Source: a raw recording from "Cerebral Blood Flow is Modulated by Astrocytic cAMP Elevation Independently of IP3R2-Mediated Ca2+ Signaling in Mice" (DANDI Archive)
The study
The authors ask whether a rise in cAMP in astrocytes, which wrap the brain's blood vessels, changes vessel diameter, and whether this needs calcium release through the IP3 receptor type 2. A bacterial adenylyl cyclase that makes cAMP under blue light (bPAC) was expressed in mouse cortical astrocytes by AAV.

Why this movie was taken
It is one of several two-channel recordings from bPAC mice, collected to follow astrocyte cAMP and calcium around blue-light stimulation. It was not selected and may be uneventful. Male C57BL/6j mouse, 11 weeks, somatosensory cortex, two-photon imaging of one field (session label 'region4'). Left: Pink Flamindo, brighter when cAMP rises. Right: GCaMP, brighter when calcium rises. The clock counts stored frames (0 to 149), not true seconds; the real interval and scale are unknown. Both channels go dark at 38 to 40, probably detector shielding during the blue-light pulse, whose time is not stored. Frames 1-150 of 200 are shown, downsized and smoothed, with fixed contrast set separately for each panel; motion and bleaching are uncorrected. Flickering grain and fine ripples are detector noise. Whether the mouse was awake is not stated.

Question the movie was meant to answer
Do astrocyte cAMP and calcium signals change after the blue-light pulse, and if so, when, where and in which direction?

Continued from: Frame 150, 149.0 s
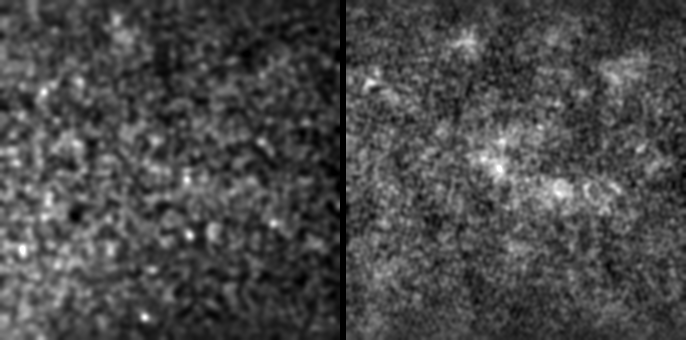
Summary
Cortical astrocytes contact synapses and vessels, and use cAMP and calcium as partly separate internal messengers. In other work, Gs-coupled receptors raise cAMP, while Gq-coupled receptors make IP3, which releases calcium through type 2 IP3 receptors. bPAC bypasses the receptors by making cAMP under blue light, and phosphodiesterases break it down.

The astrocytes stayed near rest from about 6 to 37. At 38 to 39 both channels darkened, probably from shielding during the pulse. When signal returned at 40 both messengers' signals were already up. GCaMP rose across nearly the whole field to about 50% above its pre-pulse level at 41 to 42 and was back within a few percent by 47. The lower central soma led, and the processes beside it peaked one or two frames later. Pink Flamindo rose about 20% by 42, held near 10% until about 53, and fell to baseline by about 58 to 65. A weaker shared GCaMP rise, up to about 19% at 101 to 104, followed a small tissue movement, with a brief Pink Flamindo gain, and was over by 111. No wave crossed the field. A regular pattern recurred in Pink Flamindo but averages out across the field. Percentages are of displayed brightness and approximate.

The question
Yes: both signals rise immediately after the blackout. Calcium rises fast, field-wide, and recovers within about six stored frames. The cAMP signal rises with it, outlasts it by ten or more frames, and leaves no lasting change. The late Pink Flamindo signal is too large, relative to GCaMP, to be bleed-through; the early part may include some.

Other recordings support this. GCaMP and Pink Flamindo both jump straight after the dark frames in the four other two-photon bPAC recordings examined. In one of these from the same mouse, an isolated dark frame alone was followed by no rise, so detector recovery is not the cause. A Pink Flamindo tail was present in three of those four.

The cause is less certain. bPAC-made cAMP is the simplest source of the Pink Flamindo rise, but photoswitching by blue light, known in related red sensors (PMC4846379), is not excluded; without bPAC, Pink Flamindo responded little to blue light in cultured cells (PMC5544736). The calcium rise could follow cAMP, or arousal by the light; a startle raises astrocyte calcium without detectable cAMP (PMC6981284). The pulse time, real frame interval and any light-only two-photon control are missing, so cAMP cannot be shown to drive calcium, and this movie does not test IP3 receptor type 2.

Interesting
1. A curved, almost ring-like GCaMP structure beside the lower central soma at 85 and 149 lies where signal more than doubled at 42, just after the soma. It could be an endfoot around a capillary, or a looping branch. I am fairly confident it is a lasting structure that shares that cell's calcium rise, but unsure of its identity. A dextran-filled vessel and a z-stack would test this.

2. Small bright Pink Flamindo spots recur at fixed places throughout, mostly without GCaMP partners. I am fairly confident they are not cAMP hotspots. Lysosomal autofluorescence was absent from mouse cortex at 6 weeks and present at 3 months (PMC10067636), so both lipofuscin and sensor aggregates are possible at 11 weeks. Spectral imaging, uninjected mice and lysosomal staining would separate these.

3. Calcium also rises across the field at 101, after tissue movement and without a recorded pulse. It shows that these astrocytes can share calcium events independently of blue light, perhaps through arousal. My confidence in the event is moderate to high, in the cause low. Motion tracking, light-only controls without bPAC, and IP3 receptor type 2 knockout mice would separate arousal, light and cAMP.

